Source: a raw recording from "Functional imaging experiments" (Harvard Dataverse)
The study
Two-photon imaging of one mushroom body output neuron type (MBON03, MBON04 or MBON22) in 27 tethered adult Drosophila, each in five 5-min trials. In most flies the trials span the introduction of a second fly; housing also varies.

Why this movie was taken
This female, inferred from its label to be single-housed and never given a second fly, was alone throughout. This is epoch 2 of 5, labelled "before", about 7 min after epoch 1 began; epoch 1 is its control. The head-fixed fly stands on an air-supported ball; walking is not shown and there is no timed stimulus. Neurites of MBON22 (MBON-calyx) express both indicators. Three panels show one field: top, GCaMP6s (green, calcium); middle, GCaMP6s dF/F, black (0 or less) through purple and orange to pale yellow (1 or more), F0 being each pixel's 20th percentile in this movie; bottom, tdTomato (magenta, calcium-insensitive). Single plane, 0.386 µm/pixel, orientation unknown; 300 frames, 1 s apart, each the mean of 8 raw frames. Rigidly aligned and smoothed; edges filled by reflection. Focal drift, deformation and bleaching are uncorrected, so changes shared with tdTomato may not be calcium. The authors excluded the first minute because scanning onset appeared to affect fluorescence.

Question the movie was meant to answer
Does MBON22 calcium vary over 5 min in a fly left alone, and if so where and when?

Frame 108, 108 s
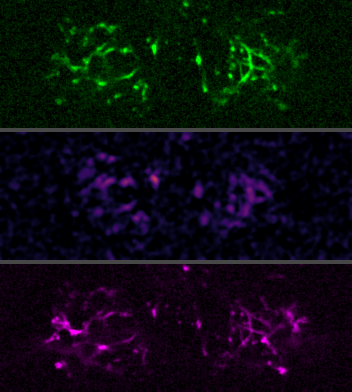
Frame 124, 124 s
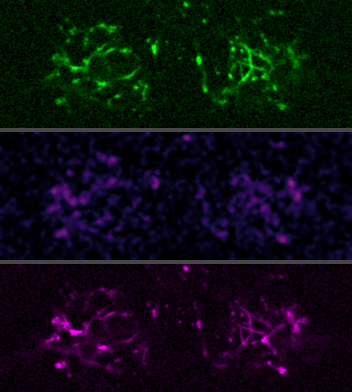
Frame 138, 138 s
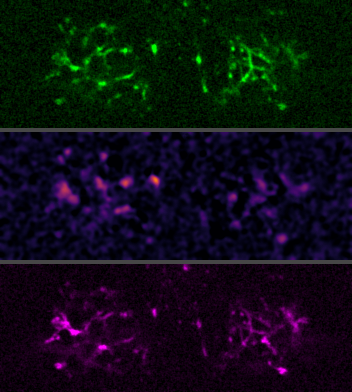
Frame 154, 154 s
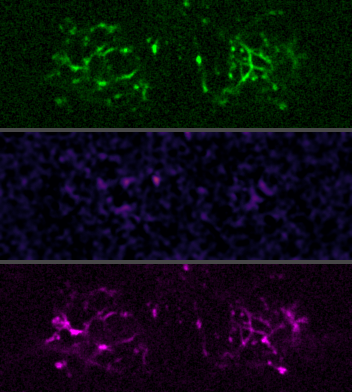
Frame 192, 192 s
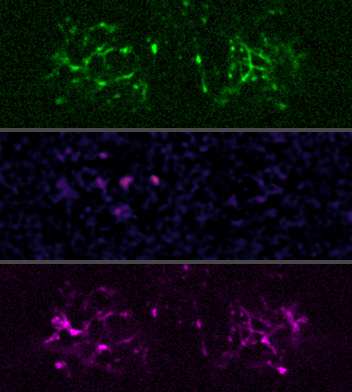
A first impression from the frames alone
Outer branches rise and fall together across the midline while tdTomato stays nearly steady. Seen: outer dF/F lights up on both sides at 124-129 s, persists to 137-138 s, and returns at 265-266 s. tdTomato in these branches looks the same. The notes measured tdTomato within about 5-6% and a between-arbor correlation of about 0.96. Established: GCaMP6s decays over about a second or more, so a plateau of some 10 s needs continuing calcium entry. Inference: this is slow spontaneous activity in a fly alone without a timed stimulus, reflecting input common to both cells, a brain state, or branches of the same cell on both sides. An unrecorded bout of walking or grooming could also be the source.

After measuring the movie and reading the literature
Two independent calcium rhythms, each matched across midline
In one fly left alone, one set of nerve branches brightened and dimmed in step on both sides of the brain in all five recordings, independently of a second set tangled with it, so a line thought to label one neuron per side may carry two signals.

What could not be tested comes first. There is one fly, one plane, no GFP control, no walking trace and no stack to follow a neurite to its cell body. Cell identity and cause are therefore inferred.

What is seen is firm. In the main movie, outer branches of the two arbors brighten together (r = 0.96) while tdTomato in them does not covary; green rises 40-56%, red 2-3%. The main event lasts from 124 to 146 s. Such durations need continuing calcium entry, since GCaMP6s decays in a second or two (established).

The check that matters was to split neurites by green/red ratio in epoch 1 alone and follow both classes in all five epochs. The low-ratio class, which contains the outer branches, is synchronous across the midline in 5 of 5 (0.90-0.98). The high-ratio inner class is also synchronous across the midline in 5 of 5 (0.56-0.83). The two classes do not correlate with each other in the ratio in any epoch (-0.11 to 0.11). So there are two signals, each bilateral, interleaved in space. I had first written that the inner branches barely change; that was wrong in absolute terms.

Could processing produce this? Averaging eight frames, rigid alignment and smoothing cannot make two interleaved sets of pixels follow different courses while matching their partners across the brain. The display's F0 was not used. Focus drift and blur would alter red. Shared laser gain cannot explain the outer class; for the inner class it is excluded in epochs 1 and 5 but not in 2-4.

Against a simple two-cell picture: the ratio is not purely two-valued, 741 pixels are intermediate, and raw green correlates weakly between classes in three epochs. Published MBON22 is one cell per hemisphere with dendrites in calyx, pedunculus and lateral horn, so I give a second labelled cell 0.6 and separate domains of one cell 0.35.

The first reader's idea of slow spontaneous activity with common drive stands. A movement source is not shown. The outer signal is higher when the image edge is steadier in 3 of 5 epochs, not significantly in epoch 2, and not in epoch 5; interior jitter agrees in 2 of 5. That is a lead towards stillness, no more.

The nearest paper opened, PMC10168698, ties brain-wide activity to walking; it does not treat MBON22 or branch classes. I found no source paper. What is left as new is the pair of independent bilateral signals in one MBON22 recording. Next: regress both masks on the archived treadmill trace and repeat in other MBON22 flies, since whole-arbor averages would mix the two.

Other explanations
1. Focus or tilt drift (0.03): red changes 2-4% while green changes 40-144% in epochs 2-4; true plane shifts show in both channels.
2. Common laser/detector gain: outer class 0.02, since the interleaved class does not follow. For the inner class 0.1: pure gain predicts a between-class r of 0.43 in epoch 1 and 0.49 in epoch 5, measured 0.08 and 0.07; in epochs 2-4 the prediction (0.18-0.27) is inside the null, so gain is not excluded there.
3. Alignment blur from jitter (0.05): would dim red too; red high-low maps are flat.
4. Non-calcium green change (0.05): no GFP-only fly.
5. Two calcium domains of one MBON22 per side (0.35).
6. One bilateral cell vs two cells with shared input: not separable; peak lag 0 at 1 s sampling. Published MBON22 is bilateral only in crepine terminals.
7. Walking or grooming: no ball data here. Jitter has the opposite sign for walking; plane jerks are not consistent triggers (the one at 197 in epoch 4 precedes the rise, most others precede no clear change).

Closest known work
NEAREST, opened (passages): PMC10168698. Same: activity across the brain of tethered flies follows behavioural state without a timed stimulus; some serotonergic areas are inhibited in walk. Differs: no MBON22, no neurite classes. New here: two mutually independent bilateral signals in one MBON22 recording.
PMC4273437 (opened, passages): MBON-calyx/MB-CP1 anatomy: one cell per hemisphere, drivers MB622B and MB242A, dendrites in calyx, pedunculus and lateral horn. No activity in the passages read.
PMC4273436 (opened, passages): MBON-calyx driver used in behaviour; no calcium data on it in the passages read.
PMC7909955 (opened, passages): MBON22 in the connectome; no physiology.
PMC11778931 (opened, passages): drivers can label extra cells or atypical projections; bears on the off-target reading.
PMC10945696 (opened): no match for MBON22.
PMC10225628 (abstract only): larval calyx MBONs and odour intensity.
PMC13724273 (abstract only): UP/DOWN states in fly sleep-control neurons with interhemispheric competition; here the sides move together, in other cells.

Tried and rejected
- My earlier claim that inner branches barely take part: withdrawn. They vary as much in absolute ratio, independently.
- Earlier outer-vs-inner correlations of 0.2-0.5 used boxes that mixed the classes; with pixel classes they fall to about 0 in the ratio.
- Baseline ratio vs fold amplitude (r = -0.92) is partly arithmetic, since a low baseline inflates fold change; no longer used as main evidence.
- Earlier p < 0.005 for jitter in epochs 2-4: epoch 2 is p = 0.06 with the class traces. Bottom-edge jitter and sharpness gave no consistent relation.
- Shift estimates from mirror-filled edges: unusable.
- Large jerks as triggers: inconsistent.

